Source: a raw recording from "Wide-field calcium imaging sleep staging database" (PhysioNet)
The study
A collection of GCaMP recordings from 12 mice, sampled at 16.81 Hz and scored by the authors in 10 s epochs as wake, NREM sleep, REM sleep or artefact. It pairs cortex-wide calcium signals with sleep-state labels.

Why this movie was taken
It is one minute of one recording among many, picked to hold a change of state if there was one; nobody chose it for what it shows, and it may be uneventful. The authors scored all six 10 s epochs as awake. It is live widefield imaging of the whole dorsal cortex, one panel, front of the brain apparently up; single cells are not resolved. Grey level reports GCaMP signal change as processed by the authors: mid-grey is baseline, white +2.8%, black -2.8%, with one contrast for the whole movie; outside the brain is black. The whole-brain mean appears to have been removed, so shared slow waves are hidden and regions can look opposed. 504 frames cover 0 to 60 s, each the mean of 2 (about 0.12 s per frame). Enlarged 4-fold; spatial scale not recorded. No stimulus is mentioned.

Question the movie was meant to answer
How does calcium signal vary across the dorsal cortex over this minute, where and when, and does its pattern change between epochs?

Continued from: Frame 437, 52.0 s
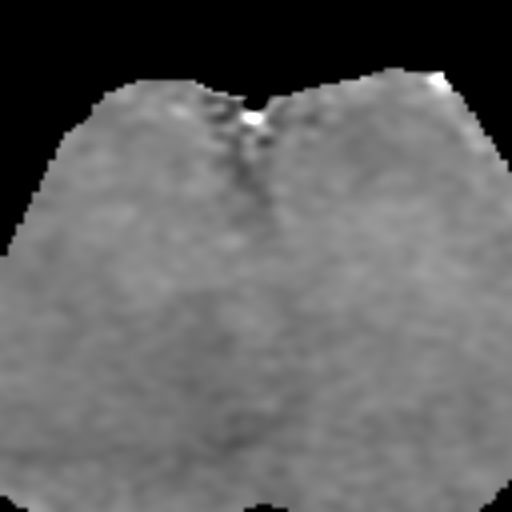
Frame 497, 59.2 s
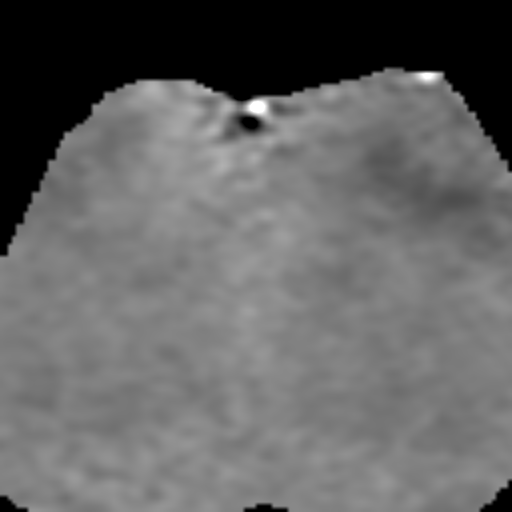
Anterior-lateral cortex goes from relatively low to high and back to low, and near the end activity hops between areas within tenths of a second. Frontal cortex sits low on both sides at 54.4 s and weakly so at 55.6 s, while sensorimotor cortex is mildly raised at 54.4 s. Sensorimotor cortex then dips on both sides at 56.4 s, to about -0.35%. By 58.0 s frontal and anterior-lateral areas are raised, and they stay so until 58.6 s. At 58.9 s compact posterior-lateral patches appear, up to 0.7% in one hemisphere and weaker in the other, and at 59.1 s medial frontal cortex rises, mainly in the hemisphere with the stronger posterior patch. In the opposite hemisphere anterior-lateral cortex is clearly low by 59.2 s. Each patch appears within about 0.1 s, which fits brief synchronous input; a movement sequence would explain the order, but behaviour is unseen. The anterior low could be reduced firing or blood inflow, and mean subtraction can sharpen it.

Posterior-lateral cortex dips on one side at 53.2 and 57.2 s, suggesting brief local changes in drive.

The midline low comes and goes, and a faint raised strip returns by 59.2 s, so the slow sinus refilling I proposed at 52.0 s now looks too simple. No lasting change of pattern appears here, consistent with wake.

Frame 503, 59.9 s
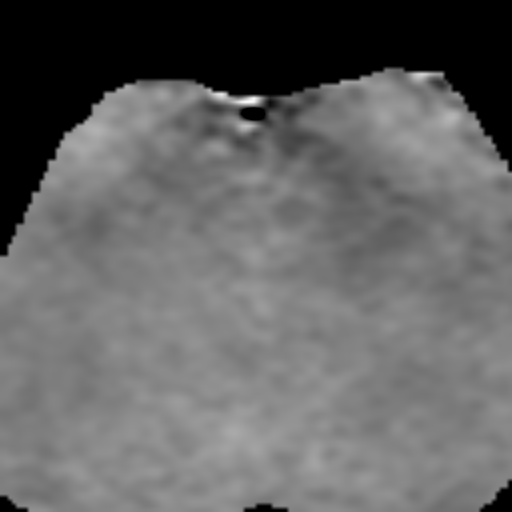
Medial sensorimotor cortex, probably hindlimb and neighbouring parietal areas, fires a brief paired burst. Patches flanking the midline rise within one sample at 59.3 s, to about 1.4% in one hemisphere and 0.9% in the other; the rise is weaker and more diffuse at 59.4 s, reaching forward along both sides of the midline, and nearly even by 59.6 s. The fast onset and graded loss fit synchronous input followed by calcium clearance. The sinus line between the patches stays lower and its posterior junction does not brighten with the burst, so this looks neuronal, unlike the earlier midline surges, although the frontal midline still flips abruptly.

Anterior-lateral cortex is low on both sides during the burst, then recovers, with its outer edges modestly raised by 59.9 s and lows behind them. This is the familiar front-back alternation, sharpened by mean subtraction, and so rapid a recovery weakens the blood-inflow explanation I gave at 59.2 s. A weaker paired rise in the same medial cortex at 47.5 s suggests that this is a recurring event, perhaps tied to small limb movements. The pattern remains compatible with wake.

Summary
Waking mouse cortex shifts activity among regions that share thalamic, callosal and arousal-related input. Firing admits calcium, which brightens GCaMP, so each patch sums many neurons relative to the subtracted whole-brain mean. Anterior-lateral cortex rises near 5, 9.7, 12.9 to 13.7, 33.2, 38.8, 43 to 44 and 58 s, often on both sides, and near 27.9 s mainly on one. Medial sensorimotor cortex tends to rise about a second later (6.1, 10.5, 14.2 to 14.9, 33.9 s) as the front falls. Posterior-lateral cortex bursts at 7.1 s, builds to about 1% at 16.3 s and flashes at 58.9 s; medial parietal cortex bursts at 47.5 and 59.3 s. Three abrupt midline surges, near 15.0, 16.8 and 33.9 s, follow the sagittal sinus and its posterior junction, so venous blood or brain movement probably dominates them; brief dips there at 7.1, 25.1 and 51.5 s may be related. After the first two surges, sensorimotor cortex stays low from about 16.6 to 33.3 s, broken only by short rises, while the central midline climbs slowly from -1.4% to above baseline.

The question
The movie answers this partly. Signal varies most between anterior-lateral, sensorimotor and posterior cortex, usually on both sides but often unequally, over tenths of a second to a few seconds. The frames at 15.5 s (anterior low, sensorimotor and posterior high), 24.1 s (paired sensorimotor lows), 34.6 s (one-sided low) and 59.9 s (anterior edges raised) show this range. The pattern does change between epochs: the sensorimotor mean is near zero in the first, about 0.3 and 0.5% low in the two hemispheres in the third, and near zero again in the fifth and sixth. That change starts within the second epoch, after the midline surges, not at an epoch boundary. Another minute from this mouse, also scored awake throughout, shows a similar surge followed by about ten seconds of low sensorimotor signal, so it need not mean sleep. Mean subtraction hides shared slow waves and behaviour is unseen, so the movie fits wake but cannot confirm it.

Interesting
1. Anterior-lateral rises precede medial sensorimotor rises by roughly 0.6 to 1.5 s (correlation about 0.56 near 1.3 s), and two other recordings of this mouse show the same order (0.39 and 0.42). Face and motor drive followed by limb and trunk activity could explain it. The order is fairly sure, the cause is not; mean subtraction sharpens the opposition. Video and muscle recording would test it.

2. The sensorimotor low from 16.6 s outlasts the midline surges by many seconds. Blood filling the tissue after movement could absorb light, or medial firing could fall. In other work, activity-independent fluorescence also changes by about 1% around locomotion (PMC12119086). Raw reflectance, haemoglobin maps and electrodes would separate these.

3. The frontal midline behind its tip and the posterior sinus junction fluctuate together through much of the minute, but differ near 18.6 and 36 s. In a recording of this mouse that includes NREM, comparable surges occur in awake epochs and none in the two NREM epochs. Movement of blood or brain is likely, its size unknown. Vessel imaging and a calcium-insensitive fluorophore would test it.

